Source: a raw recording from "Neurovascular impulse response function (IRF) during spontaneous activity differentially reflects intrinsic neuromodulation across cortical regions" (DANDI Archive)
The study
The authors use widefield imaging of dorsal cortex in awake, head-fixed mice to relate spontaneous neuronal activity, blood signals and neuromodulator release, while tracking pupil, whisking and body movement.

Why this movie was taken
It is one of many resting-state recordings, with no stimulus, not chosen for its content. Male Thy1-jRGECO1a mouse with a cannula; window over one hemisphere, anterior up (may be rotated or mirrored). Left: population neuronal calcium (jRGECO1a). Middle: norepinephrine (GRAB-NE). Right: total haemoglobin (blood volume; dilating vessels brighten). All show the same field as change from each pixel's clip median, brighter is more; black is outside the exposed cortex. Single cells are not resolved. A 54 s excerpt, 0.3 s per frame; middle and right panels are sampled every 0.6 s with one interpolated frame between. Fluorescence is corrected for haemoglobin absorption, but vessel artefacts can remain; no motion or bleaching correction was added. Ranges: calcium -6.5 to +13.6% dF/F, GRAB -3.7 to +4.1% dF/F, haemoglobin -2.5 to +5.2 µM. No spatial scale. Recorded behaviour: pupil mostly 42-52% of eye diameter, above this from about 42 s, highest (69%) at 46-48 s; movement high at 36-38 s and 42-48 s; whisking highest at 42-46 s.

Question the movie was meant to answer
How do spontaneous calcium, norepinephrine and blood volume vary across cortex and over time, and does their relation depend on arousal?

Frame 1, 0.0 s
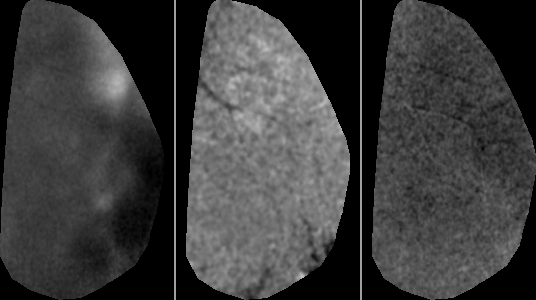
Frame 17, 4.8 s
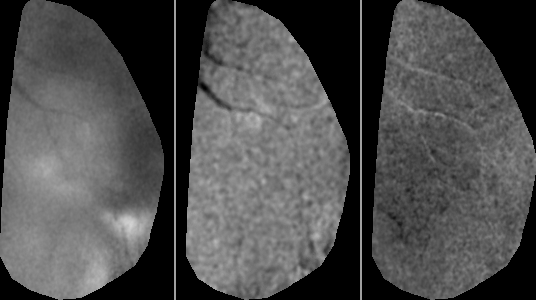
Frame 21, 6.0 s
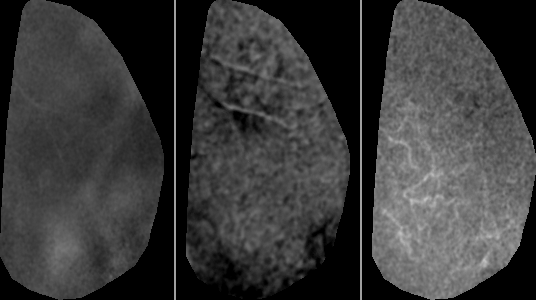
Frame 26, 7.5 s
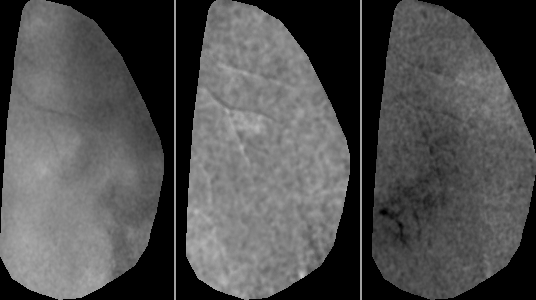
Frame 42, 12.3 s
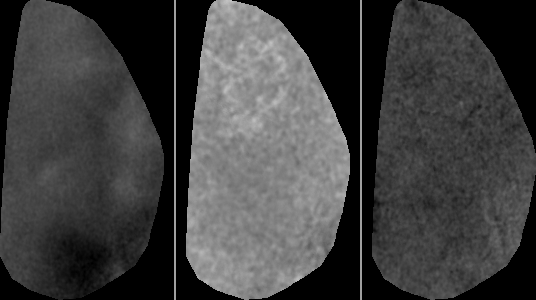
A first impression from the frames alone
The same small anterolateral population stands out as broad activity ends. Seen: a compact focus at nearly the same place is present at 0.0 s and again at or just after the collapse of broad activity at 18.3, 25.5, 36.9, 38.4 and 54.0 s. It is weak or unremarkable at the peaks of surges such as 17.4, 24.6, 37.5 and 53.4 s. The notes mention it case by case but not as a repeating phase of the cycle. Inference: this could be a late stage of a travelling sequence, release from inhibition when the network falls silent, or a small orofacial action such as a lick, swallow or sniff that coincides with the end of each surge.

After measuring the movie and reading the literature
A flickering frontal patch, loosely tied to surges
In one resting mouse, a small patch at the front and side of the cortex flickers at a fixed place, and in this 54 s clip it stood out within 1.5 s after 8 of 15 cortex-wide activity peaks (about 5 expected by chance), partly because its surroundings faded first.

The two tests that would settle this could not be run: the full 10-minute recording, and jaw, lick or breathing records. The specific claim, that the patch marks the collapse of broad activity, came out weakly: only 7 of 20 steep falls are followed by an event, and 9 of 14 events lie near a fall, no more than chance.

The patch itself is real. All 14 events found by an open threshold lie within about 5 pixels of one point at the anterolateral edge. No pixel there is saturated, local blood volume rises 0.6-1.2 s later, and the same place lights up in the other resting run of this mouse. Local neural activity is the likely source, though image motion was not measured.

The looser claim, that the patch stands out after cortex-wide peaks, has some support. Relative to its surround it is unremarkable at the peak and stands out 0.9-1.2 s later (family-wise p 0.006), with an event after 8 of 15 peaks against 33% by chance. But 7 peaks have none, the effect vanishes without the five peaks near the listed times, and the first half alone is not significant. In the mouse's other run it depends on threshold, p 0.22 to 0.017.

The reader's own refutation partly applies. The patch is active during surges: its calcium rises with the rest, peaks about one frame later and fades more slowly than its surround. At +0.9 to +1.2 s it is not above chance in absolute terms, and at 24.6 s it was brighter than at 25.5 s. A subtraction of the surround turns this slow decline into an apparent late event. The lag of about 0.3 s forms a continuous anterolateral strip, but is 0.07 s in the mouse's other run and 0.02-0.03 s in two other mice. It is not a general rule, and sampling every 0.3 s limits it.

Cause is untested. The average decline speaks against release from inhibition; an orofacial action remains open. The nearest paper, PMC10592480, already reports strong, poorly synchronised resting fluctuations in anterior lateral frontal cortex that quieten with locomotion. Here the patch was flat during arousal at 42-48 s compared with earlier, but similarly flat windows followed when movement was mostly low, so that link is not established. What is left as new is a weak timing preference in one clip. Area identity is inferred from position, and the source paper could not be read.

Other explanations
1. Events unrelated in time to surges, with frames chosen by eye: for, the result depends on the named peaks, only the second half is significant alone, replication depends on threshold; against, family-wise p 0.006 over the whole clip. About 20%.
2. Release from inhibition when the network falls silent: predicts an absolute rise in the focus as the rest falls. On average the focus declines after +0.3 s, against it; some single events do rise in absolute terms while the rest is low (6.3, 38.7 s). No manipulation tests it. About 5-10%.
3. Small orofacial action (lick, swallow, sniff): untestable, no jaw, lick or breathing record. In 2 s bins L is unrelated to movement (rho 0.01) and not significantly to whisking (rho 0.30, p 0.13); bins this coarse would miss brief actions. A second lateral site at about (120,197) is co-active at 3 of 14 events (18.3, 37.2, 38.7 s), correlation 0.17 against shuffle SD 0.09, highest 0.24 when it follows by 0.3 s. About 15% as contributor; can overlap with the best explanation.
4. Artefact: the spot is fixed, unsaturated and present in two runs, against display or noise. Motion was not measured. A weak same-time GRAB rise (p 0.036, and p 0.03 at 2.4 s, uncorrected) could be chance, bleed-through or imperfect haemoglobin correction. About 5% for the spot; more for the small lag.

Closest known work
Nearest, PMC10592480 (opened in passages): awake-mouse widefield calcium. At rest, anterior lateral frontal cortex fluctuates strongly (about 0.1-6 Hz), is less synchronised with posterior cortex, quietens before and during locomotion, and the fluctuations have random phase with no discernible sensory or motor correlate. Same: likely area and partial independence at rest. Left as new: only a tendency for a compact focus to stand out 0.9-1.2 s after global peaks (8 of 15), in one clip. Their "random phase" is about trial-averaged data, so it does not directly contradict this.
PMC6859494 (opened in passages): tongue-jaw motor cortex 2.1-2.6 mm lateral, 1.5-1.8 mm anterior to bregma, connected with tongue-jaw sensory cortex. Same: possible identity. Differs: stimulation mapping and a lick task.
PMC8285666 (opened in passages): frontal and orofacial sequences in a whisker-lick task. Differs: task-evoked.
PMC5328594 (opened in passages): spontaneous motifs and axonal connections; general relative.
PMC5910292, PMC3928052, PMC6596702 (spontaneous propagation, motifs, cycling modules): not in the open collection, not read; they may already hold the lag.

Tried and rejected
Events at the moment of steepest fall (not significant) and global slope at events (p 0.48); reliable sensory-motor partner site (3 of 14 events); movement and whisking bins; blockade movie as replicate; two bilateral mice as lag replicates; arousal quietening (only lowest 11% over all windows). Several windows and thresholds were tried; only the main peak-triggered test was corrected over lags.
Could not be run: full recording, face video, licking, respiration, image-motion check.
Could processing make it? Median subtraction and smoothing cannot place events in time. Contrast against a surround does convert a slower local decline into an apparent event. Calcium was taken every 0.3 s without averaging, so the lag is at or below one frame and activity faster than about 1.7 Hz can alias. Haemoglobin was interpolated from 0.6 s. A 54 s excerpt gives only 15 peaks.

